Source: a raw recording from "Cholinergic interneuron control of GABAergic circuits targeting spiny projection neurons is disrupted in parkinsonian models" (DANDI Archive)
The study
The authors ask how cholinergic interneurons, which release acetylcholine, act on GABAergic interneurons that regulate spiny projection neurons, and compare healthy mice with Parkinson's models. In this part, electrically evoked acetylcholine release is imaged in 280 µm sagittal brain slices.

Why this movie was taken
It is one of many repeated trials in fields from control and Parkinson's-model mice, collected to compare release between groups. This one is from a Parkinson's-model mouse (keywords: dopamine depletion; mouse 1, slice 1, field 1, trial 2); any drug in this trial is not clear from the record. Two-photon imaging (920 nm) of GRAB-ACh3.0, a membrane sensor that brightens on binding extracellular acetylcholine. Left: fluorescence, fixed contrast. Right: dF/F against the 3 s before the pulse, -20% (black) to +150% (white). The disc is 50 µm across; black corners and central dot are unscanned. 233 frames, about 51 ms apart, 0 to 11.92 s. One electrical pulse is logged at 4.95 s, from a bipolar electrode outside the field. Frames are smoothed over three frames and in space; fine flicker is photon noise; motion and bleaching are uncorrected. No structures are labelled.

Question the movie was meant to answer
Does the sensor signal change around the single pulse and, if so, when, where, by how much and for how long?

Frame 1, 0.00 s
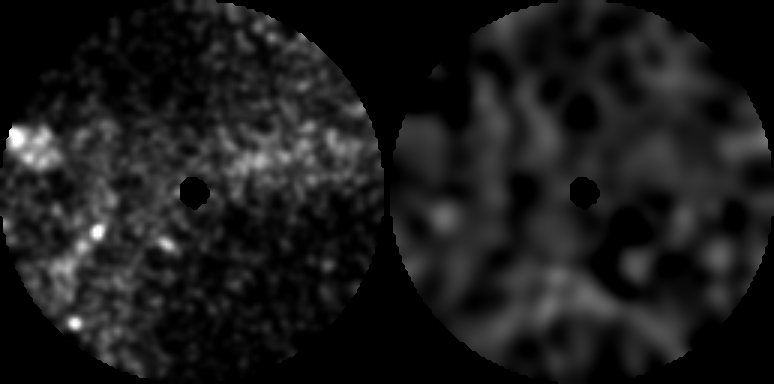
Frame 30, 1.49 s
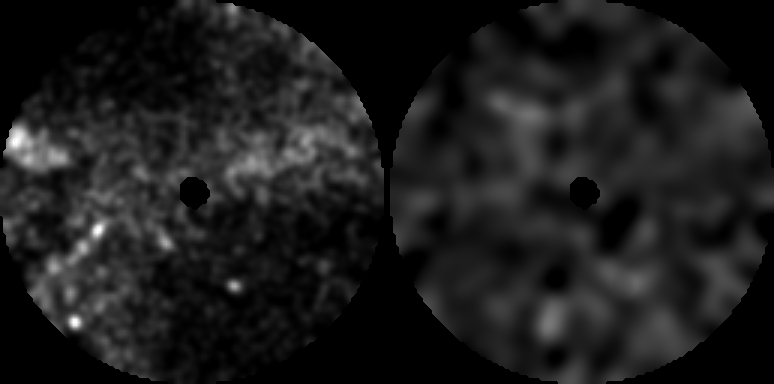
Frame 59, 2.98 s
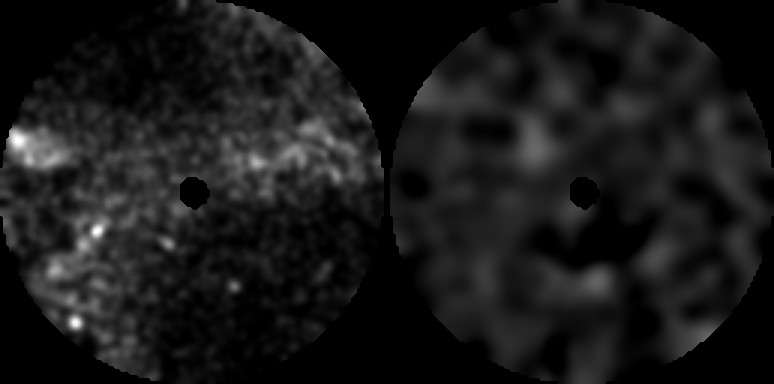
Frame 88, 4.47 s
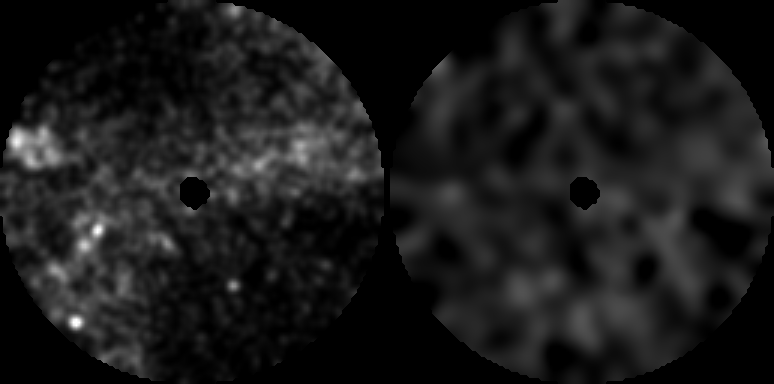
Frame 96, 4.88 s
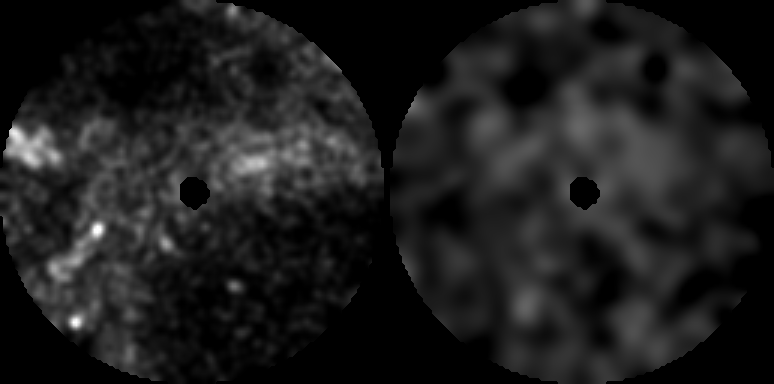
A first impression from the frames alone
Small local acetylcholine rise without stimulation. Seen: around 1.34 s both raw fluorescence and dF/F rise over a patch that the notes measure at about 12-16 µm and 25-30%. It is gone within about 0.2 s, while the edge patch and puncta stay steady. At 1.49 s a weaker dF/F streak remains several µm away along the band's upper border. Known: cholinergic interneurons fire spontaneously in slices. Inference: one or a few axons released together, and the patch may show the reach of one arbor branch in dopamine-depleted tissue. The later streak could be a second site or noise.

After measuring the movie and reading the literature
Small spontaneous flash, probably acetylcholine, in brain slice
About 3.6 seconds before any stimulation, a patch roughly 10 micrometres wide in a brain slice brightened by about a quarter for 0.1–0.2 seconds; a similar flash was clear in 2 of 6 recordings and weaker in a third, from a healthy control, so it is probably ordinary local acetylcholine release and not a sign of disease, although no drug test was available to prove the cause.

The question is whether acetylcholine is released locally in a striatal slice when nothing is stimulated. The tests that would settle it, sensor block, TTX and recording from nearby cholinergic interneurons, cannot be run on these files, so the cause below is inferred.

What is seen: at 1.34 s, 3.6 s before the pulse, a patch of neuropil beside the scan centre brightens by 22-33% and is back to baseline about 0.2 s later. It is the largest deviation outside the pulse response (z 8.5-8.9; next positives 5-6), and 15 matched noise surrogates reach only 5.4. It is about 12 um across if it scales with resting brightness, which fits better than an added blob. The tissue does not move in plane and the bright edge patch stays flat. The rise is strongest in one sector of the spiral scan, where a light leak should make a ring, although 3-12% remains elsewhere at that radius. Smoothing can stretch it by a frame but does not create it. The reader's second streak, at 1.49 s, is not detected.

The event is clear in 2 of 6 movies, both under one subject id (the other: frame 40, z 11.3, about 9 um). A weaker pair of foci appears in a control movie (z up to 7.0) and is less firmly above noise. Three movies have none as clear. Nothing here ties the event to dopamine loss, and six movies cannot give group rates.

What is inferred: cholinergic interneurons fire spontaneously in slices, and single-site ACh is reported to spread over about 0.75 um, so a 10 um patch suggests several varicosities releasing together. Against this, kinetics do not identify the ligand: the main event decays faster than the evoked response, the rec_16208083 event more slowly than its own, and a time-reversed template does as well in two of the three movies. All counted events fall 1.3-2.1 s into their recordings and none after the pulse, which may be chance, post-pulse depression or a light-onset effect.

The source passages I found treat this sensor only as evoked responses averaged over three trials. Spontaneous, small ACh events in slices are nonetheless known: a preprint cites Liu et al. 2022 for them, a paper I could not open. The nearest one I opened shows local spontaneous dopamine release in slices at about one event per minute. This is a new case of a known kind; what it adds is a hint that this dataset's baselines hold countable local events.

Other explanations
1. Photon noise: about 2% for this event and rec_16208083 (8.3 and 10.6; surrogate maxima 5.4 and 7.2). Not firmly excluded for the control event (7.0 vs 5.7 in its own 15 surrogates, but one surrogate of another movie reached 7.2; with the slow template 7.3 vs 6.9).
2. Motion or focus shift: about 3%. Frame shift at most 0.05 px, edge patch steady. A local axial twitch is not measurable.
3. Light leak, laser or detector transient: about 2%. With spiral scanning a within-frame light change should give a ring. The rise is 30% in the event sector and 3-12% elsewhere (main), 27% vs 2-4% (rec_16208083). In the control movie this test is not clean: 17% vs up to 11.5%, and 12% vs up to 10.6%, partly because there are two foci.
4. Debris drifting out of focus: about 7%. It would add a blob regardless of sensor pattern; the scaling fit is better for the events in three movies, but the models overlap and this is modest evidence.
5. Release provoked by the imaging laser: about 7%. All counted events fall 1.3-2.1 s after the start and none after the pulse; the mean whole-field trace has a 1.0-1.3% hump at frames 38-42, mainly from the two movies with events then. Chance clustering or post-pulse depression would look the same. Not testable here.
6. Non-cholinergic brightness change (pH, flavin): about 4%. Not tested; the speed argues against it.

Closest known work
NEAREST OPENED: PMC10611775: two-photon GRAB-DA2m in sagittal slices saw infrequent local dopamine release, spontaneous and ChI-evoked, about 1 event per minute, at changing locations; also ACh waves in vivo with GRAB-ACh3.0. Same: local spontaneous transmitter events in slice under two-photon. Differs: the slice sensor was for dopamine, not ACh.
NEAREST OVERALL: PMC9081985 (Liu et al. 2022, Science): tried, not in the open collection. Known only through a citing sentence in PMC13174615 (opened): slice imaging showed spontaneous ACh events with 3-4x smaller spread than a following dopamine event. Same: spontaneous, confined ACh events in slices. Unverified: their absolute size, optics, kinetics.
PMC7850973 (opened): ACh spread length about 0.75 um at single release sites; GRAB-ACh3.0 tau_off about 900 ms. Differs: evoked, single-site.
PMC12711930 (opened): heterogeneous striatal ACh in behaving mice in about 50 um tiles; in vivo, different sensor.
PMC8878708 (opened): review and model; varicosity density about 0.2 per cubic um.
PMC11976267 (opened): used to trace Liu et al.
LEFT AS NEW: only the roughly 10 um size and 0.1-0.2 s time course seen in this dataset's unanalysed baselines, including slices labelled dopamine-depleted.

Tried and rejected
A later second site at 1.49 s: not detected. A disease-specific event: rejected as a claim because a control movie has a weaker one. Sensor-like asymmetric decay as proof: the time-reversed template did as well or better in the main and control movies (7.4 vs 7.0; 7.9 vs 7.3), worse only in rec_16208083 (9.5 vs 12.2). Late detections at frame 190 (rec_16208083, z up to 7.9; rec_16208116) and 194 (rec_16208118): low amplitude (about 5-12%), near trace ends, not counted; for the first and last of these an added blob fits better than scaling. Fractional rises in the dark area: noise there is 16%, not interpretable. Positive control for detector and maps: the pulse response, clear in all six movies (47-79% whole-field). The sensor's original paper could not be opened.

